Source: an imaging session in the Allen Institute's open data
# A slow seesaw among VGLUT2-lineage cells in superficial motor cortex

This mouse was bred so that glutamate-releasing neurons would glow when active. Near the top of cortical layer 2/3, that should mean mostly pyramidal cells, which sit dark and flash now and then. Twenty-two of the 37 cells followed here did just that. Another 14 behaved quite differently: they stayed bright and wandered up and down over seconds, as inhibitory interneurons often do.

These sustained cells held most of the order in the recorded group. Seven rose and fell as a team, two moved against them, and several kept the same delays relative to one another whether the mouse was resting or drinking. Meanwhile the one neuron that the mouse was supposed to learn to control showed no sign of learning. It had little need to, because noise in its signal was usually enough to deliver the water spout.

## The cells and the experiment

The mouse was a 16-week-old female, 12 days into water restriction. Her number of earlier training sessions is not recorded. The calcium indicator XCaMP-G was switched on by Cre recombinase driven from Slc17a6, the gene for the vesicular glutamate transporter VGLUT2. Such a switch is permanent, so it marks cells that expressed the gene at any time in their history. The cells also carried the opsin ChRmine, but no photostimulation was recorded.

A two-photon microscope imaged one plane of primary motor cortex, 120 µm deep, 30 times a second. The experimenter picked the 37 cells by hand, so their proportions are no census of the tissue. One was nearly silent.

The head-fixed mouse first sat for about three minutes with no task, here called rest. She then had 39 trials, over 11 minutes, of a brain-computer interface task. On each trial a spout withdrew and a tone sounded. The fluorescence of one "conditioned cell" then drove the spout back in steps. If it covered about 6 mm within 10 seconds, the next lick released water. Licks registered only when they touched the spout, and brain position was measured about every 0.7 seconds. The mouse sat in a tube, and no record of her pupil, face or limbs was available, so arousal can only be inferred.

## 1. The labelled cells come in two kinds

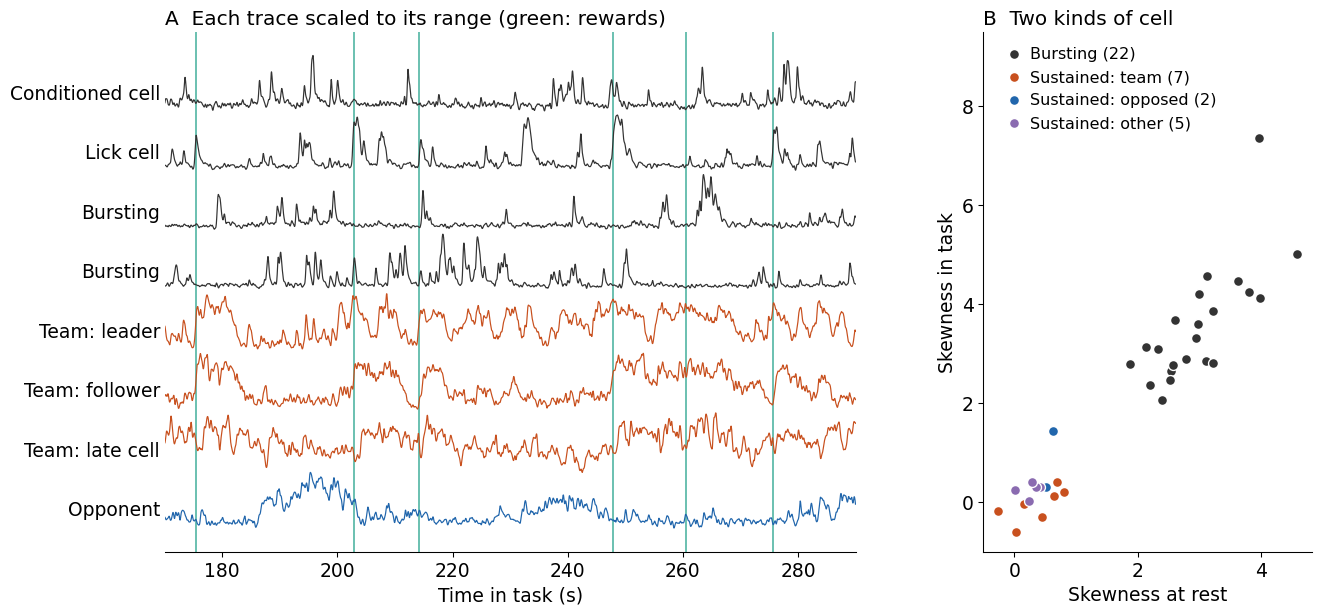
The two kinds separate by skewness, a number that is high when a trace is mostly flat with rare peaks and near zero when it swings evenly both ways. At rest the 22 bursting cells had values of 1.9 to 4.6, and the 14 sustained cells had values of −0.3 to 0.8. None lay between, and the groups still did not overlap during the task. Sustained cells were 1.9 times as bright, and their fluctuations lasted about twice as long (median correlation times of 1.6 and 0.8 seconds).

The bursting cells were sparse and quick. During the task the median cell produced 14 detectable calcium events a minute, with a range across cells of 4 to 19, and was active 10% of the time. A typical event doubled its fluorescence, and its largest quadrupled it. Isolated events fell to half height in about 0.15 seconds. At an average moment, two of the 22 cells were active.

Brief events of this kind are what short bursts of spikes produce in pyramidal cells. A bright, wandering trace more probably reflects continuous firing whose rate goes up and down, so that single events merge. Slow calcium handling or an excess of indicator could also blur a trace. Yet these were not simply inert, overfilled cells, since some responded to events in the task within a few tenths of a second.

## 2. Seven sustained cells form a team, and two oppose it

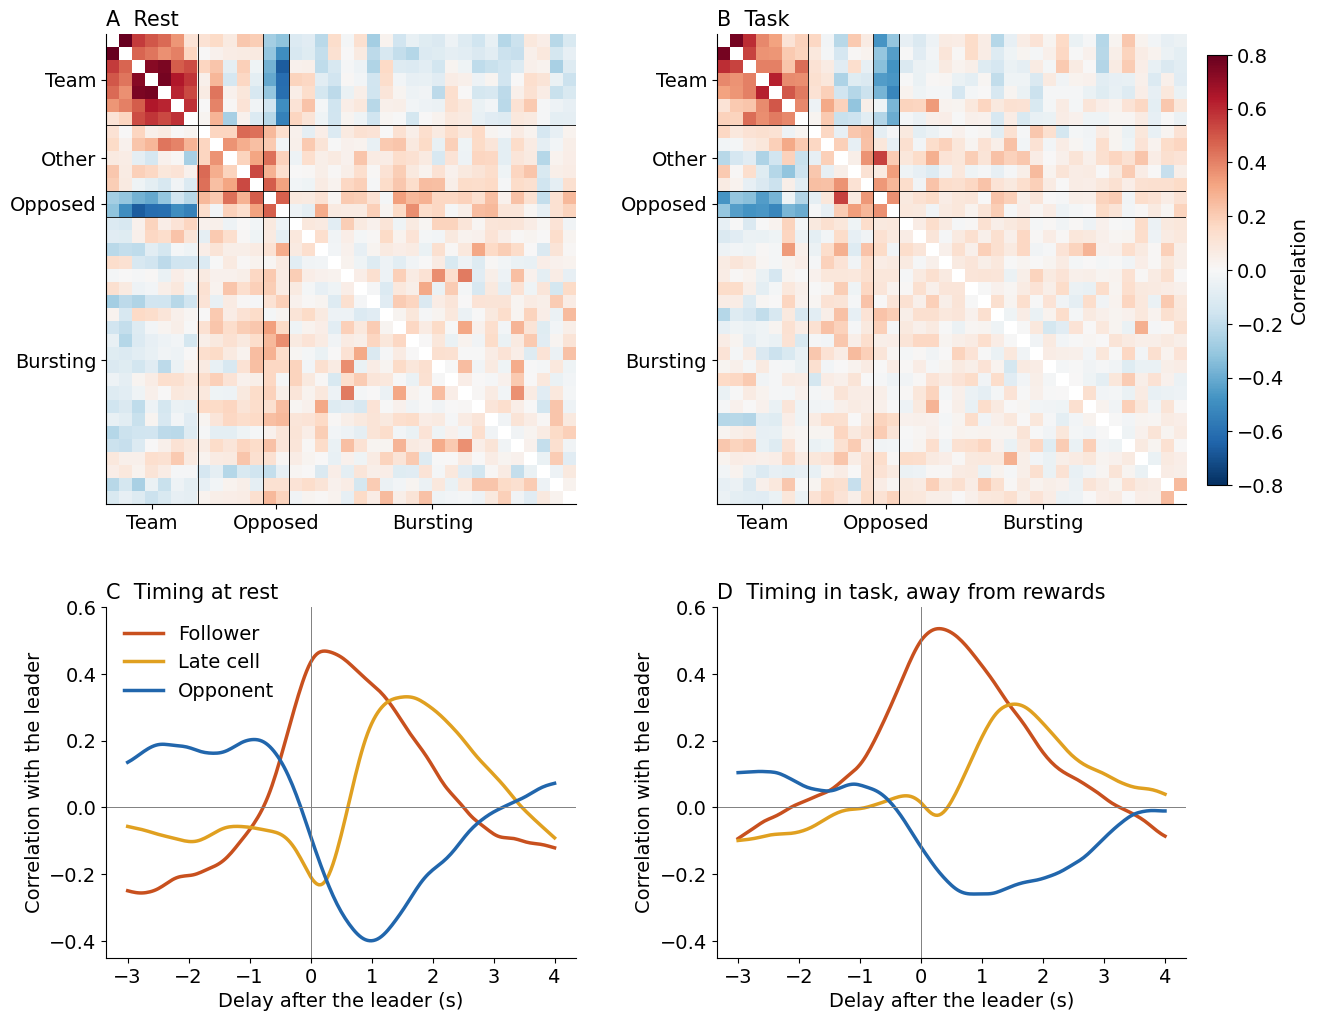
Bursting cells were nearly independent of one another, with a mean pairwise correlation of 0.05 both at rest and in the task. Seven of the sustained cells, the team, had a mean correlation of about 0.5 at rest and 0.39 in the task. Two others fell when the team rose. The clearer of these, the opponent, correlated with the team's average at −0.70 at rest and −0.62 in the task. The remaining five sustained cells had weaker ties to the team.

The task barely changed who went with whom. Across all 91 pairs of sustained cells, the pattern of correlations at rest matched that in the task with a correlation of 0.91. The same comparison for bursting cells gave 0.22, although their weak correlations are also harder to measure.

A moving brain could fake a seesaw by carrying some cells into focus and others out. Brain position did account for 3 to 29% of the variance of individual sustained cells. With position, slow drift and shared background glow removed, however, team members still correlated at 0.29 during the task, and the opponent correlated with individual members at −0.30. Removing the average responses to trial events did not weaken the team further. Two members were so alike (about 0.8) that they could be parts of one neuron, but dropping one left the team's correlation almost unchanged, at 0.38.

The likeliest mechanism is a common input that reflects the animal's state, exciting some cells and suppressing others. The team might instead inhibit the opponent directly. Correlations cannot distinguish these arrangements.

## 3. Several sustained cells keep their order in time

The team did not move as a rigid block. Take one of its fastest members as the leader. At rest, a second member, the follower, tracked the leader best at a delay of 0.23 seconds. The opponent reached its low point 1.0 second after the leader. A third member, the late cell, first dipped and then peaked 1.6 seconds after the leader.

During the task, in periods away from rewards, those delays were 0.30, 0.9 and 1.5 seconds, although the late cell's dip had nearly vanished (panels C and D above). All six relationships were stronger than any found in 150 comparisons with the traces shifted out of register. These cells were chosen as clear examples. The other four team members moved with almost no delay, and two of them had a second peak nearly 2 seconds later.

Water and trials were therefore not needed to produce the order. Fixed delays also argue against simple displacement of the brain, which would change all cells at the same instant.

A second is far too long for a direct synaptic delay. Part of each lag may reflect how quickly a cell accumulates and clears calcium, but slow calcium alone would not make the late cell dip before rising. One guess is that each spontaneous movement or moment of alertness delivers both fast synaptic input and a slower neuromodulatory push, and that each cell weighs the two differently.

## 4. The team runs high during the task and sinks between drinks

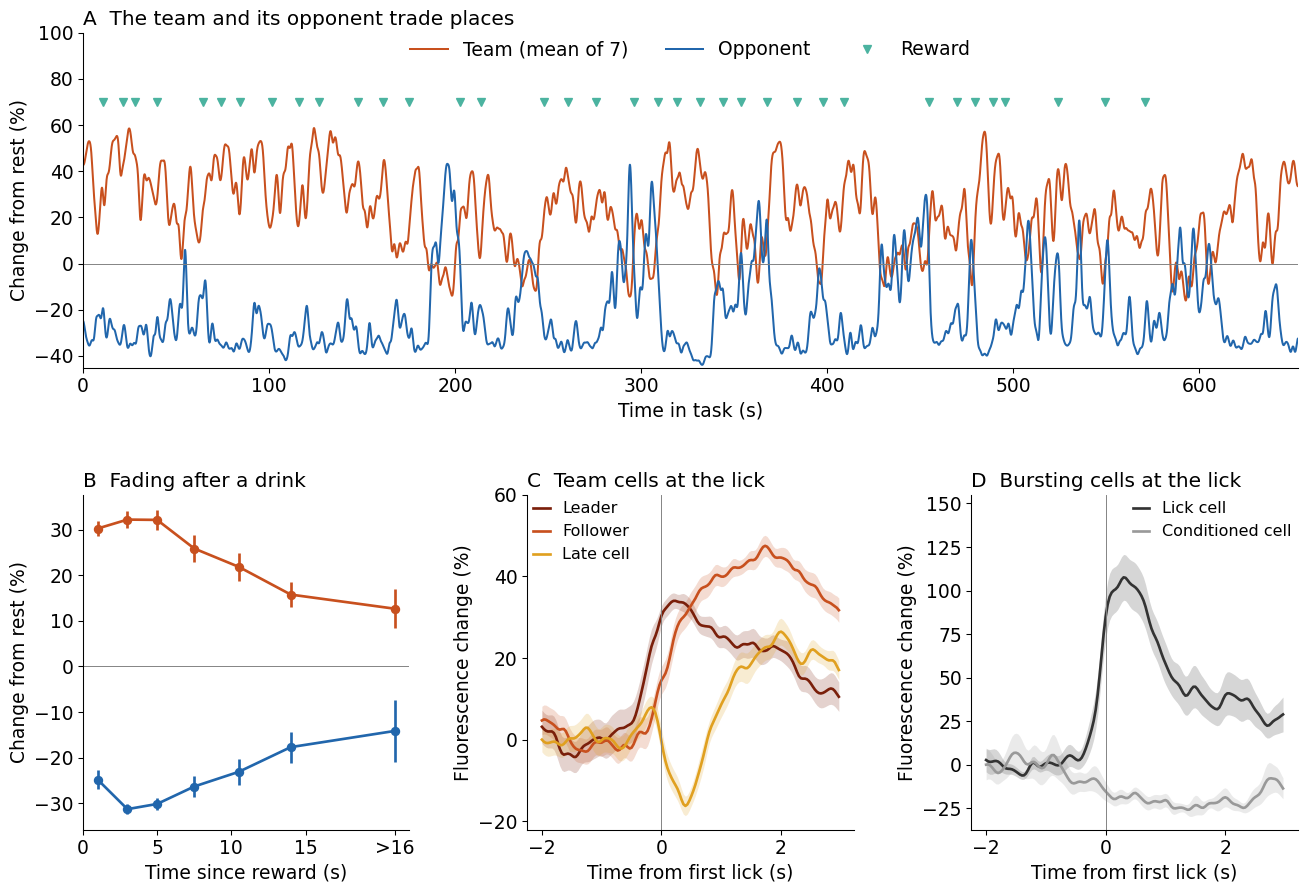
Every team member was brighter during the task than its resting average, by 13 to 35%. The opponent was 22% dimmer, and the median bursting cell changed by only 3%. Across the 14 sustained cells, how closely a cell followed the team at rest predicted how much it brightened in the task (rank correlation 0.87). The shift thus ran along a direction in which these cells already moved on their own, and the task need not have caused it. The team brightened by 31% between the first and last minutes of rest, with no task at all. Against that last minute its gain in the task was 16%, and two members gained little or nothing.

Within the task, the team stood 32% above its resting average from 2 to 6 seconds after a reward, a period that usually included the start of the next trial. It sank to 13% above rest once more than 16 seconds had passed. The opponent did the reverse, recovering from 31% below rest to 14% below. The team declined in all 11 gaps between rewards that lasted over 16 seconds, and in 10 of them after allowing for brain position and drift.

This looks like arousal or bodily activity, renewed by a drink and a new trial and then fading. The team was more active when the brain was jostling, a rough sign of body movement (correlation 0.39 in the task, but only 0.19 and within chance at rest).

The team gave no clear reading of the wish to drink. Its level when the spout arrived did not predict how long the mouse took to lick (rank correlation about −0.1). It could also rise without water. Late in the session, while the spout sat untouched within reach, it averaged 10% above rest for half a minute and 28% for the next.

## 5. The sequence begins before water arrives

The first lick after the spout arrived, which also released the water, was the event that moved the most cells. It changed the activity of 11 of the 14 sustained cells and 7 of the 22 bursting cells, some upward and some downward. After allowing for brain motion, which itself accompanies licking, the counts were 8 and 6. Six cells responded to the start of a trial, and only two changed after the spout came within reach.

At the lick, the order seen at rest appeared again (panel C above). The leader was halfway to its peak about 0.2 seconds before the tongue touched the spout. It peaked 34% above its prior level and rose on 34 of 36 rewards. The follower reached half height 0.2 seconds after contact and peaked at 46%, 1.7 seconds after contact. The late cell dropped by about 15% at 0.4 seconds and rebounded to a peak near 2 seconds.

The team briefly split at this moment. Only three of its seven members were raised through the first second, while three, including the late cell, dipped. Two members made their main rise 4 to 6 seconds after the lick, when the next trial had usually begun.

Water cannot have triggered the leader's rise, which preceded it. The leader also rose on each of three unrewarded lick bouts, and it jumped when the spout withdrew, just ahead of the tone. The size of its response was unrelated to the number of licks that followed. It probably signals the onset of an action or an alerting event. The later responses could reflect licking, swallowing or the water itself.

One bursting cell stood out. This lick cell doubled its fluorescence on average, rising steeply around the moment of contact, and gave a large event on 27 of 36 rewards, where chance would give about 9. It did not join the leader's spontaneous rises at rest, so it probably receives different input. More than half of its large events came away from any recorded lick, so it may follow mouth movements that never touched the spout, or something broader.

The lick cell was the exception among its kind. The timing of rewards and trial starts predicted more than 5% of the variance, in held-out trials, for nine sustained cells but for only this one bursting cell. Even in sustained cells the median was just 7% and the best 29%. Most activity in these cells followed something other than the trial schedule.

## 6. Noise was enough to move the spout

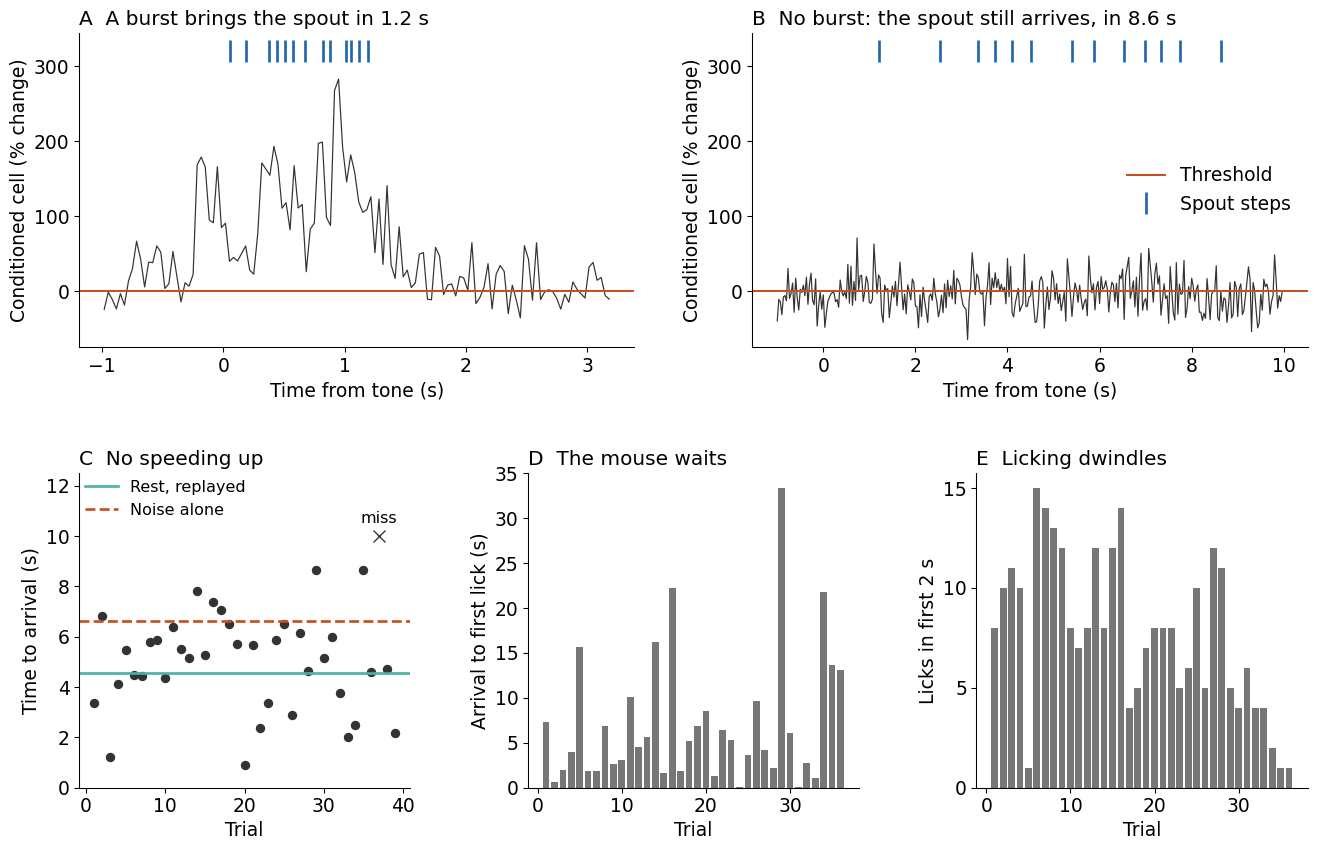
The conditioned cell was an ordinary bursting cell, and it really did control the spout. Its fluorescence predicted the number of steps in each second with a correlation of 0.94. A strong burst could complete the 13-step journey in about a second.

But the threshold for stepping lay near the cell's resting brightness, and the signal was noisy from frame to frame. Even between calcium events, 42% of frames exceeded the threshold. Upward flickers advanced the spout and downward flickers cost nothing, so the noise worked like a ratchet. The spout took 1.6 steps a second during quiet stretches, compared with 4.4 around events. Nearly half of all approach steps (47%) fell in quiet stretches. On five trials the cell gave no detectable event. The spout arrived on four of them, in 6.8 to 8.6 seconds, and fell two steps short on the fifth, the session's only miss.

A model of the spout, tuned to reproduce the real arrival times (correlation 0.95), shows how little was required. Given only the cell's quiet frames in scrambled order, it arrived in a median of 6.6 seconds and met the deadline every time, somewhat better than those five real trials. Given the cell's activity from rest, it arrived in 4.6 seconds. The real trials as a whole took a median of 5.3 seconds. Some quiet frames may contain undetected spikes, but their flicker was close to random.

The mouse's 36 rewards in 39 trials are therefore no evidence of skill.

## 7. The conditioned cell showed no learning, and the mouse stopped drinking

Arrival times did not shorten over the session (rank correlation with trial number 0.00). The cell's baseline brightness sagged by about 10%, making late trials harder, but allowing for this revealed no improvement. Real trials were no faster than imaginary ones started at arbitrary moments in the same recording, which took 5.1 seconds. The conditioned cell produced 20 events a minute at rest and 16 in the task, a modest fall shared by its bursting neighbours (medians of 16 and 14) and perhaps partly due to drifting focus.

Its timing was no help either. It produced 13 events a minute while the spout was approaching and 18 a minute after arrival, when they no longer counted. In the 2.5 seconds after each reward it fell to 7 a minute, about half the rate expected by chance. Drinking was thus accompanied by quieting of the very cell being rewarded.

The mouse herself was in no hurry. On rewarded trials she left the spout untouched for a median of 4.8 seconds after it arrived, for more than 10 seconds on eight trials, and once for 33 seconds. Her licks in the first two seconds of a reward fell from about 10 in the first dozen trials to about 5 in the last dozen. She made no recorded lick on the last three trials, although the spout arrived on two of them and once waited for over a minute.

In other mice, learning in this task is fast, even with the threshold likewise set at the cell's median resting brightness. Daie and colleagues (2026, bioRxiv preprint) found that the conditioned neuron's activity rose 2.2-fold on average by the fortieth trial, and that the spout made most of its journey in the last second before reward. Here the cell's bursts were not needed for water, and water usually came seconds after the spout had arrived. Both conditions should weaken any plasticity that depends on reward closely following activity. Inexperience or low thirst may also have contributed, and 39 trials cannot show whether learning would have come later.

## What might the sustained cells be?

This session shows, in one mouse, that a VGLUT2-lineage label includes two sharply different patterns of activity, and that the sustained pattern carries a slow, two-sided signal in which several cells keep a repeatable order. It does not identify the cells.

Other work offers a comparison. In the upper layers of visual cortex, inhibitory subtypes differ systematically in how they follow brain state (Bugeon and colleagues, 2022, Nature). Interneurons that express vasoactive intestinal peptide (VIP) track pupil size and locomotion. Across cortex, including motor cortex, most of them are activated by reward or punishment, some rapidly and some with a delay (Szadai and colleagues, 2022, eLife). The team resembles these cells in its slow swings and its staggered responses around a drink.

It is therefore tempting to guess that the label has caught some interneurons, perhaps through brief expression of the gene during development. Two observations call for caution. The genetic label points to glutamatergic cells, and a continuously firing class of superficial excitatory neurons would fit the traces too. Also, VIP cells are thought to release pyramidal cells from inhibition, whereas the bursting cells here produced fewer events when the team was high: 10.7 a minute in the team's top third of activity against 13.6 in its bottom third during the task, with a difference in the same direction at rest. Staining these cells for inhibitory markers would test the guess. Until then, cells in this mouse line should not be assumed to be a single excitatory population.

